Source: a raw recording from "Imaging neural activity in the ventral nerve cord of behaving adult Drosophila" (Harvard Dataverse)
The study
The authors open the dorsal thorax of adult flies, removing flight muscle and part of the gut, for two-photon imaging of the nerve cord and neck connective while the tethered fly can walk or groom on an air-supported ball.

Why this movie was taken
It is one whole trial of many, collected to learn when Moonwalker Ascending Neurons, which project from nerve cord to brain, are active during behaviour. There is no control group. Left: x-z cross-section of the neck connective in an adult female, MAN > GCaMP6s, tdTomato; depth is vertical. Cyan is GCaMP6s (calcium), red is tdTomato (activity-independent), white is both. The line labels a dorsal and a ventral pair; spots are not individually identified and left/right is unrecorded. Shifts or changes shared by both colours suggest tissue motion, which is uncorrected. Right: infrared side view; computed yellow marks pixels that moved during that frame; black before 1.6 s means no video. 300 frames, 0.821 s apart, 0-245.4 s, each a mean of 2 scans; one behaviour snapshot per frame, so steps and walking direction are unresolved. 0.104 µm/px horizontally; other scales unknown. No air puff was detected.

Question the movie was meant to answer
Does calcium in these axons change over the trial, and do any changes coincide with particular movements of the fly?

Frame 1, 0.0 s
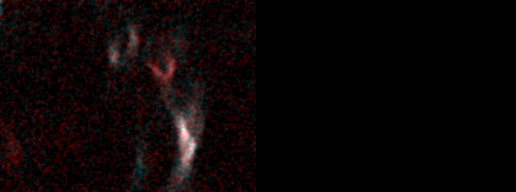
Moonwalker Ascending Neurons carry signals from the leg- and body-controlling circuits of the ventral nerve cord, through the neck connective, to the brain. In earlier work, activating the moonwalker neuron set, which also includes descending neurons, drove flies to walk backward, with the ascending cells thought to help sustain it. When these neurons fire, spikes should open voltage-gated calcium channels in the axons, and GCaMP6s brightens as it binds calcium, fading over roughly a second or more. tdTomato ignores calcium, so a real response should raise GCaMP6s relative to tdTomato, whereas tissue moving through the imaging plane changes both. The trial asks whether such responses accompany particular spontaneous movements.

At present the connective shows no clear sign of strong axonal activity. Two small neighbouring spots near the dorsal surface carry both markers weakly and are plausibly the dorsal axon pair. A V-shaped profile beside them is mostly tdTomato, suggesting little calcium there if it is axonal. The deeper, elongated structure is bright in both markers, so its brightness alone probably reflects abundant labelled membrane or cytoplasm; a faint streak beside it leans toward GCaMP6s. One frame cannot establish baseline, and without video yet, the fly's behaviour is unknown.

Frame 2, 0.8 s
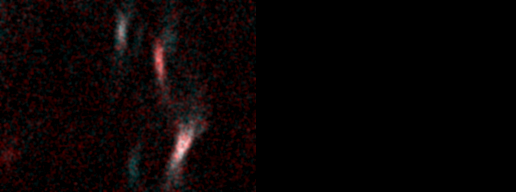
The connective appears to have moved within the neck, with no sign that the axons fired more. The dorsal, middle and deep profiles all change shape or position in both markers. The mainly tdTomato profile, a V before, is now a single streak, and the bent deep structure has straightened. Calcium entry should instead raise GCaMP6s within a profile over tdTomato. The tdTomato-rich profile keeps its bias, and the deep one looks if anything slightly poorer in GCaMP6s, a difference too small to interpret from one frame.

The two dorsal spots I took for an axon pair have become one clear spot, so they may have been a single axon caught in two positions, because each frame averages two scans. The dorsal pair could then be this spot and the tdTomato-rich streak, and the ventral pair the bright profile and its faint, GCaMP6s-leaning neighbour. Body or gut movement could have tugged the connective, but no video yet shows what the fly did.

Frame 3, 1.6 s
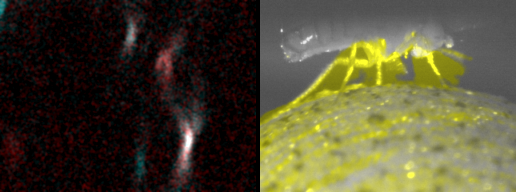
The fly is already walking, or at least moving its legs vigorously against the ball, when the video begins. Motion covers the legs from front to hind, and streaks across the ball's surface texture suggest it is turning, which fits stepping better than grooming. When this started, and in which direction the fly walks, cannot be told.

The connective is shifting with or alongside this effort: the dorsal spot, the deep bright profile and its GCaMP6s-leaning neighbour all move sideways the same way, and the tdTomato-rich profile folds into a hook again. The GCaMP6s-rich patch entering at the dorsal edge is probably tissue carried into view.

The deep profile's core has turned from tdTomato-leaning to nearly balanced. That could be calcium rising in a putative ventral axon as leg circuits engage, but its reshaping could also sample a different part of it. The dorsal spot shows no comparable gain, so a walking-related response is only a possibility.

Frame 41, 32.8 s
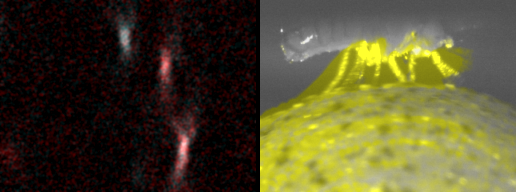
The dorsal Moonwalker axons have had two calcium transients, both arising well after the legs began to move. During a stand from 5.7 to 11.5 s, GCaMP6s falls relative to tdTomato in the dorsal spot, the tdTomato-rich streak and the deep profile. Movement begins at 12.3 s, yet the dorsal spot and streak stay low for about 3 s, then both rise severalfold by 15.6-16.4 s. The connective is displaced at 15.6 s, but the gain outlasts that shift, so motion cannot readily explain it. The shared response favours these two as the dorsal pair.

The deep profile climbs sooner, by 14.0 s. In the next bout all three gain again at 23.0 s, and by 23.8 s the deep profile turns GCaMP6s-rich, so this putative ventral axon clearly responds.

All then decay over several seconds as the fly stops and rubs its forelegs, until by 32.8 s the dorsal spot is nearly balanced and its partner tdTomato-rich again. The legs have been moving since about 31.2 s without a dorsal gain, although the deep profile is already rising. Leg movement alone therefore does not trigger the dorsal axons at once. They may need some particular action within the bout, or drive that accumulates.

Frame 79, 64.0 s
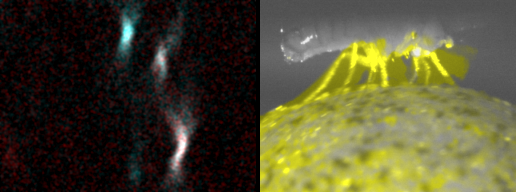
The dorsal axons are firing in repeated bouts, and their rises again trail movement onset. With the legs active since about 31.2 s, GCaMP6s jumps over tdTomato in both at 35.3 s. It dips in both near 43 s while the legs still move, recovers by 44.3 s and is high at 48.4 s. It falls across the stand from 49.2 s and keeps falling until 55.8 s although movement restarts at 54.2 s. Then both jump again at 56.6 s and remain high now. The partner holds a nearly constant share of the dorsal spot's ratio, which strengthens their pairing and probably reflects common nerve-cord input.

The faint deep neighbour brightens and fades with them, so a ventral axon may be co-active. The bright deep profile is tdTomato-leaning at 37.8 s, low at 53.3 s and nearly balanced now. Its resting balance favours tdTomato, but relative to that its swing is as large as theirs. At 59.1 s all four profiles double as the connective shifts between averaged scans, consistent with four separate axons.

The fly stands at 37.8 s with high calcium and at 53.3 s with low, so instantaneous posture does not predict activity. The second stand is older, which fits calcium outlasting a bout.

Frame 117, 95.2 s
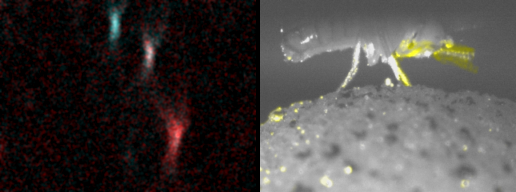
The dorsal Moonwalker axons quieten during movement and then rest, and become active again late in each new bout. GCaMP6s starts falling in both after 64.8 s while the legs and ball still move vigorously, and goes on falling through a brief stop at 68.1 s to 70.6 s, so sustained movement does not keep them active. Both jump at 71.4-72.2 s, then fall across the stand from 75.5 s until all clear profiles are tdTomato-dominated at 84.5 s. Movement resumes at 86.2 s. A small, brief dorsal gain follows at 87.0 s, and the large jump comes only at 91.1 s. The signal is still high in the dorsal pair now, with the forelegs moving in front of the head, probably rubbing, and the ball nearly still.

The bright ventral profile rises steadily from 87.0 s, ahead of the main dorsal jump, and nears balance at 74.7 and 91.1 s, but it is tdTomato-rich now with its neighbour barely visible. Dorsal and ventral pairs may therefore receive partly different nerve-cord input, with the ventral signal following leg movement more promptly.

Foreleg rubbing may recruit dorsal axons, although their rise began earlier. At 84.5 s the profiles double while the legs hold still, so internal movement, perhaps gut, probably shifts the connective.

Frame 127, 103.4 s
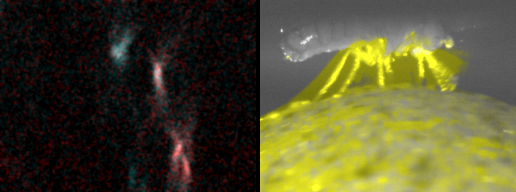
The Moonwalker axons lose calcium while the fly rubs its forelegs and regain it just after the whole body starts moving. With the ball nearly still, GCaMP6s falls relative to tdTomato in both dorsal axons from 95.2 to 99.3 s, and the bright ventral profile stays tdTomato-rich. This argues against my suggestion that rubbing recruits the dorsal axons; the high signal at 95.2 s may have been left over from the movement around 91 s.

The hind legs begin to move at 100.1 s, and by 101.0 s all visible legs and the ball are moving, probably in walking, yet calcium is still low. By 101.8 s GCaMP6s gains on tdTomato in the dorsal pair and bright ventral profile, and the faint deep neighbour reappears. The rise persists at 103.4 s, about threefold in the ventral profile but more modest in the dorsal spot. The connective shifts too, but motion alone would not readily raise this ratio in all of them.

This first gain comes 1-2 s after the legs start. The dorsal jumps at 15.6, 35.3, 56.6 and 71.4-72.2 s came about 2.5-4 s after movement began or resumed. GCaMP6s would round off a prompt response rather than hold it back so long, so the dorsal drive itself probably arrives late in a bout.

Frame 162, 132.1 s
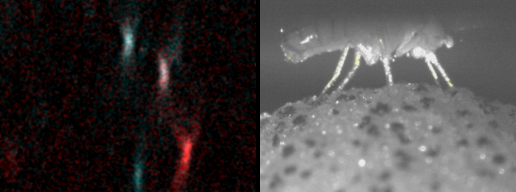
The dorsal Moonwalker axons go through two activity cycles that do not simply mirror the fly's movement. GCaMP6s peaks in both at 105.0-105.9 s, then declines while the legs and ball keep moving, and both are low once the fly has stood for about two seconds at 113.3 s. Movement returns at 116.5 s. Both axons stay tdTomato-dominated for some 3 s, then switch strongly to GCaMP6s at 120.6-121.5 s and stay high through vigorous movement until about 130 s. Now the fly stands again, and both have fallen but not to the earlier low, plausibly calcium still decaying from the bout.

The bright ventral profile follows a different course within the same bout. It rises with the dorsal pair until 120.6 s, then loses GCaMP6s while they climb, and is strongly tdTomato-rich from 123 s although the legs move hard throughout. This divergence is the clearest sign so far that the pairs receive separate inputs, and it shows that leg movement alone does not sustain the ventral signal either. Its faint neighbour is clearest just after the fly stops at 112-114 s and stays visible now, so it too departs from the dorsal rhythm. Backward walking cannot be tested here.

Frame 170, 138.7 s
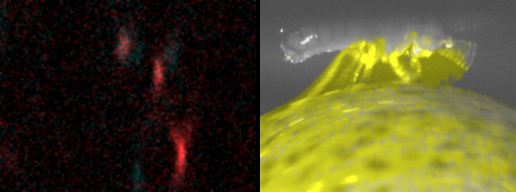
The dorsal Moonwalker axons return to low calcium while the fly stands, then remain low as a new movement bout starts. With legs and ball still from 132.1 to 136.2 s, both lose GCaMP6s relative to tdTomato at the same proportional rate, with a time constant near 5 s. The partner looks tdTomato-rich first only because its resting balance lies further toward tdTomato. This supports my reading of the earlier signal as leftover calcium, cleared once firing dwindled.

Movement begins by 137.9 s, when the legs blur but the ball has barely turned; now the legs and ball move vigorously, the forelegs sweeping ahead of the head. Neither dorsal axon gains GCaMP6s. This well-timed onset agrees with low signals early in other bouts and offers no sign of firing before movement, though brief firing could escape detection.

The faint deep neighbour fades alongside them, so it may share the dorsal rhythm after all; the bright ventral profile stays tdTomato-rich and is at its lowest here.

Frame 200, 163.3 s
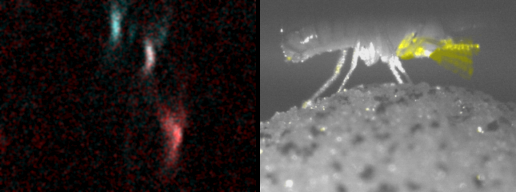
The dorsal Moonwalker axons give the delayed response expected from the last onset, then another cycle tied to movement. Still low at 140.3 s, over 2 s into the bout, both rise abruptly at 141.2 s and continue up at 142.0 s even as the fly briefly slows almost to a stop. They stay raised when movement resumes and at 146.9 s.

The fly stands from 150.2 s, and at 151.0 s the dorsal spot is still strongly GCaMP6s-rich. By 155.1 s, with legs and ball unchanged, both axons have fallen. One posture with two calcium levels supports calcium outlasting a recently ended bout, cleared within about 4 s once firing drops. Movement restarts at 156.8 s, and both jump at 159.2 s, again with a lag of over 2 s. They remain high now during foreleg rubbing on a nearly still ball; as at 95.2 s, this could be leftover calcium or new firing.

The bright ventral profile starts to gain at 139.5 s, before the dorsal pair, and again by 158.4 s. It moves toward balance at 142.0, 147.7 and 159.2 s and is tdTomato-rich at 155.1 s. These swings of about fourfold are comparable with the dorsal ones, so it does respond to movement, though it did not persist through the bout of 116-130 s.

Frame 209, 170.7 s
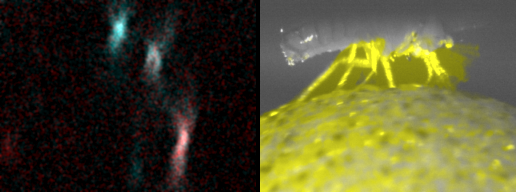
The dorsal Moonwalker axons lose calcium through foreleg rubbing, then regain it as the fly moves its whole body. While the other legs stay planted and the ball is nearly still, the dorsal spot fades from GCaMP6s-rich to balanced by 165.8 s, and its partner turns tdTomato-rich. This favours leftover calcium as the explanation for the high signal at 163.3 s and, as at 95.2-99.3 s, argues against rubbing as a strong drive.

By 167.4 s all visible legs move and the ball starts turning, yet calcium is at its lowest here. Both axons edge up together from 168.3 s, then jump at 169.9 s, about 2.5 s after onset, and both are high now, roughly three times their low. This well-timed onset again supports firing that arrives some way into whole-body leg effort, probably walking, later than GCaMP6s build-up alone would readily explain.

The bright ventral profile begins to rise at 169.1 s and also reaches nearly three times its low, while its faint neighbour strengthens. Ventral recruitment is therefore proportionally similar, although this profile's tdTomato-heavy balance keeps it from looking GCaMP6s-rich.

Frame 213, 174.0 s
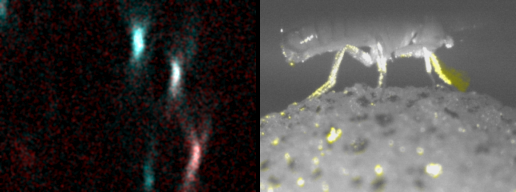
The dorsal Moonwalker axons hold high calcium as the movement bout winds down. All visible legs and the ball still move at 171.5-172.4 s, but by 174.0 s the fly stands with mainly one foreleg swinging and the ball nearly still. Both axons dip in GCaMP6s relative to tdTomato at 172.4 s, then partly regain it by 174.0 s. Leftover calcium alone should only decay, so the recovery suggests some firing continued into the last leg movements, although a dip this brief may be mostly noise or motion. The greater brightness now is not all calcium: tdTomato rises too, probably because the connective is steadier and the profiles less smeared.

The faint deep neighbour stays GCaMP6s-rich and strengthens, again keeping company with the dorsal pair. The bright ventral profile stays tdTomato-leaning but holds the raised ratio it gained early in this bout, nearly three times its level at 168.3 s, so it too remains recruited. If movement now stops, the dorsal signal should fall within a few seconds.

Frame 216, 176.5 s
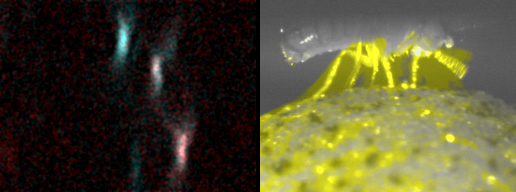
The Moonwalker axons carry raised calcium through a brief pause into a new movement bout. The fly stands with all visible legs planted at 174.8 s, but by 175.6 s the legs and ball move vigorously again, so my prediction of a fall with stillness is barely tested: the stop was shorter than the several seconds calcium has taken to clear here.

The dorsal spot stays strongly GCaMP6s-rich throughout, and its partner stays near balance, changing by only about a tenth. Leftover calcium topped up by a little continued firing would explain this; neither axon yet shows a clear fresh gain.

Movement onset also displaces the connective: both dorsal profiles double at 175.6 s, each copy keeping its own marker bias, then reappear shifted sideways. Both markers dim together, so the lower brightness is probably mostly motion. The bright ventral profile still leans to tdTomato but keeps its raised ratio, if anything edging up, while its neighbour looks fainter.

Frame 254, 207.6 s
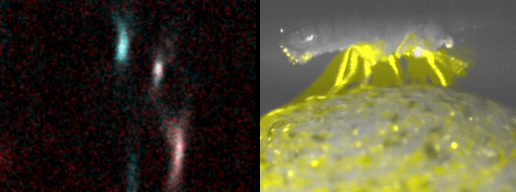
The bright ventral profile gives one of its strongest responses of the recording, then all clear profiles run through further activity cycles with movement. From 177.3 to 180.6 s, in vigorous whole-body movement, the ventral profile roughly doubles its ratio and turns GCaMP6s-rich, with the dorsal pair also high. This confirms strong ventral recruitment in some bouts. It is still near balance as the fly stands at 181.4 s, and everything decays.

Movement restarts at 184.7 s. Both dorsal axons are low at 185.5-187.1 s although the legs and ball move, then jump at 187.9 s and stay raised through 195.3 s. The dorsal spot is still strongly GCaMP6s-rich early in the stand at 197.0 s. The fly stands from 196.1 to 201.9 s, and by 202.7 s, as the legs just start to move, both axons are tdTomato-rich. That supports my prediction of calcium clearing within several seconds of stillness.

In this latest bout the dorsal pair again waits, jumping at about 206.8 s, some 4 s after the legs start, whereas the ventral profile climbs from 204.4 s. All are high now; the ventral gain since 202.7 s, about fivefold, is proportionally at least as large as the dorsal one. Ventral and dorsal drive thus overlap but differ in timing.

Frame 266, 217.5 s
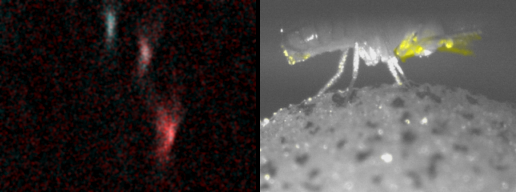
The Moonwalker axons fire through the end of a whole-body movement bout, then lose calcium as the fly changes to foreleg rubbing. The fly pauses briefly at 208.5 s, with the ball still and one foreleg moving. GCaMP6s dips relative to tdTomato in both dorsal axons by 209.3 s as movement restarts, then climbs to a peak at 211.7-212.6 s in vigorous leg and ball movement. A one-second pause is therefore followed by a partial dip, consistent with firing that lapses and is renewed some seconds into the new effort.

The decline has begun by 215.0 s as the legs stop. It continues as the forelegs extend ahead of the head at 215.9 s, with the middle and hind legs mostly planted and the ball nearly still. Now the dorsal spot is close to balanced and its partner tdTomato-rich. This further fall during rubbing strengthens the case that rubbing recruits these axons weakly, if at all.

The bright ventral profile nears balance at 212.6 s and is now strongly tdTomato-rich, having lost proportionally more than the dorsal pair, while its neighbour fades from view. All four thus share this cycle. The connective shifts dorsally too, but displacement alone would not readily lower the ratio in all three remaining profiles.

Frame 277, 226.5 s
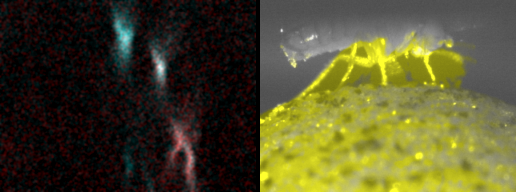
The Moonwalker axons fall to a low while the fly pauses with its forelegs held out, then respond together to a new whole-body movement bout. The dorsal spot loses its GCaMP6s lead by 219.1 s, and both dorsal axons are tdTomato-rich at 220.8-221.6 s, with the other legs planted and the ball nearly still. Extended forelegs alone therefore do not keep them active.

The legs and ball move vigorously by 223.2 s, probably in walking, yet calcium remains low. Both dorsal axons edge up by 224.9 s and jump at 225.7 s, about 2.5 s after the legs started; now the spot is strongly GCaMP6s-rich and the partner about balanced, each some five times its low. This again fits firing recruited part-way into whole-body leg effort, and shows no sign of activity preceding movement.

The bright ventral profile rises from 224.9 s to about four times its low, moving from strongly tdTomato-rich toward balance, and its faint neighbour strengthens. In this bout dorsal and ventral profiles are recruited nearly together. The ventral profile's fork probably reflects the connective shifting between averaged scans, but motion would not readily raise the ratio in all the profiles.

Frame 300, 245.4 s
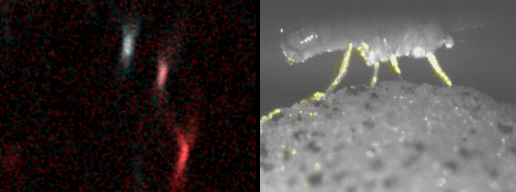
The dorsal Moonwalker axons stay active through the end of one whole-body bout and through another, then lose calcium as the fly settles into a final stand. Both keep raised GCaMP6s relative to tdTomato while the legs and ball move at 229.8 s and into the stand at 233.1 s. The bright ventral profile has meanwhile gone from near balance to tdTomato-rich, so its signal fades first. The legs restart at 234.7 s. The dorsal pair, still high, shows no abrupt jump, while the ventral profile recovers only part-way.

The dorsal pair is still high at 242.1 s, with the ball nearly stopped. By 245.4 s, with the feet and ball almost unmoved, the dorsal spot is near balance, its partner tdTomato-rich and the faint ventral neighbour almost gone, again fitting calcium clearance after a bout.

Over the trial, dorsal calcium follows whole-body leg movement, probably walking, but typically rises 2.5-4 s into a bout, sometimes falls while the legs still move, and decays over several seconds at rest. Foreleg rubbing recruits it little. The bright ventral profile changes by a similar factor and usually earlier. In other flies, moonwalker ascending neurons were more active in backward walking and pushing of the ball than in forward walking (PMC10076225), so the late rises may mark such actions, which cannot be resolved here.

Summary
Moonwalker Ascending Neurons carry signals from nerve-cord motor circuits to the brain. Spiking should let calcium into their axons, raising GCaMP6s relative to tdTomato. Here, a putative dorsal pair cycled together between low and high calcium throughout the trial, about sixfold, broadly with bouts of whole-body leg movement, probably walking.

At most onsets the dorsal axons stayed low for 2.5-4 s of leg movement, then rose abruptly: legs at 12.3 s and calcium at 15.6 s, 137.9 and 141.2 s, 167.4 and 169.9 s, 223.2 and 225.7 s. They could also fall while the legs kept moving (64.8-67.3, 105.9-110.8 s). After bouts calcium outlasted movement, then decayed with a time constant near 5 s (132.1-136.2, 151.0-155.1, 242.1-245.4 s). It also fell during foreleg rubbing or extension (95.2-99.3, 163.3-165.8, 215.9-221.6 s).

The bright, putatively ventral profile has a more tdTomato-heavy balance, but its ratio also changed about sixfold and usually rose earlier in a bout. It turned GCaMP6s-rich at 23-26 and 177-181 s, yet fell from 121 to 130 s while the dorsal pair was high and the legs moved. The connective shifted repeatedly, but tissue motion alone would not readily produce these recurring ratio changes.

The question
Partly answered. Calcium does change: the dorsal axons are high at 64.0 s, low at 138.7 s and high again by 142.8 s. Dorsal and ventral ratios both follow movement bouts with a delay, far more closely than when the movement record is shifted in time. Rises coincide with whole-body leg movement, not standing or, strongly, foreleg rubbing.

Movement alone is not sufficient for the dorsal axons, since the first seconds of most bouts pass without a rise. In a trial of another fly (fly 1, 16:15) the brightest, presumably dorsal, pair stayed low through most movement. Other flies' moonwalker ascending neurons were most active in pushing and backward walking (PMC10076225). Sampling every 0.82 s with one behaviour snapshot cannot show individual steps, backward versus forward walking, or which leg action matters. Correlation in one fly does not establish cause.

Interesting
1. Dorsal calcium rises late and abruptly in a bout, beyond the one-frame uncertainty in timing. GCaMP6s kinetics alone would give a gradual rise rather than a silent wait. A specific action such as pushing or backward stepping, or drive that accumulates to a threshold, could explain it. The lag is fairly certain, its cause a guess. Track legs and ball rotation at high speed and align them to the rise.

2. The bright ventral profile usually rose before the dorsal pair, by about 1-2 s, and diverged from it strongly at 121-130 s. The pairs may receive different inputs, or this profile may not be a MAN axon. The divergence is fairly certain, identity is not. Trace the profiles to their cell bodies and image with motion correction.

3. The two dorsal axons kept an almost constant proportion to each other, with no consistent lead. That fits shared drive with different marker balance, and shows no sign of side-specific responses here. The dorsal spot's brightest peaks reach the display limit, so small differences could be hidden. Compare raw signals in identified left and right axons during turns.

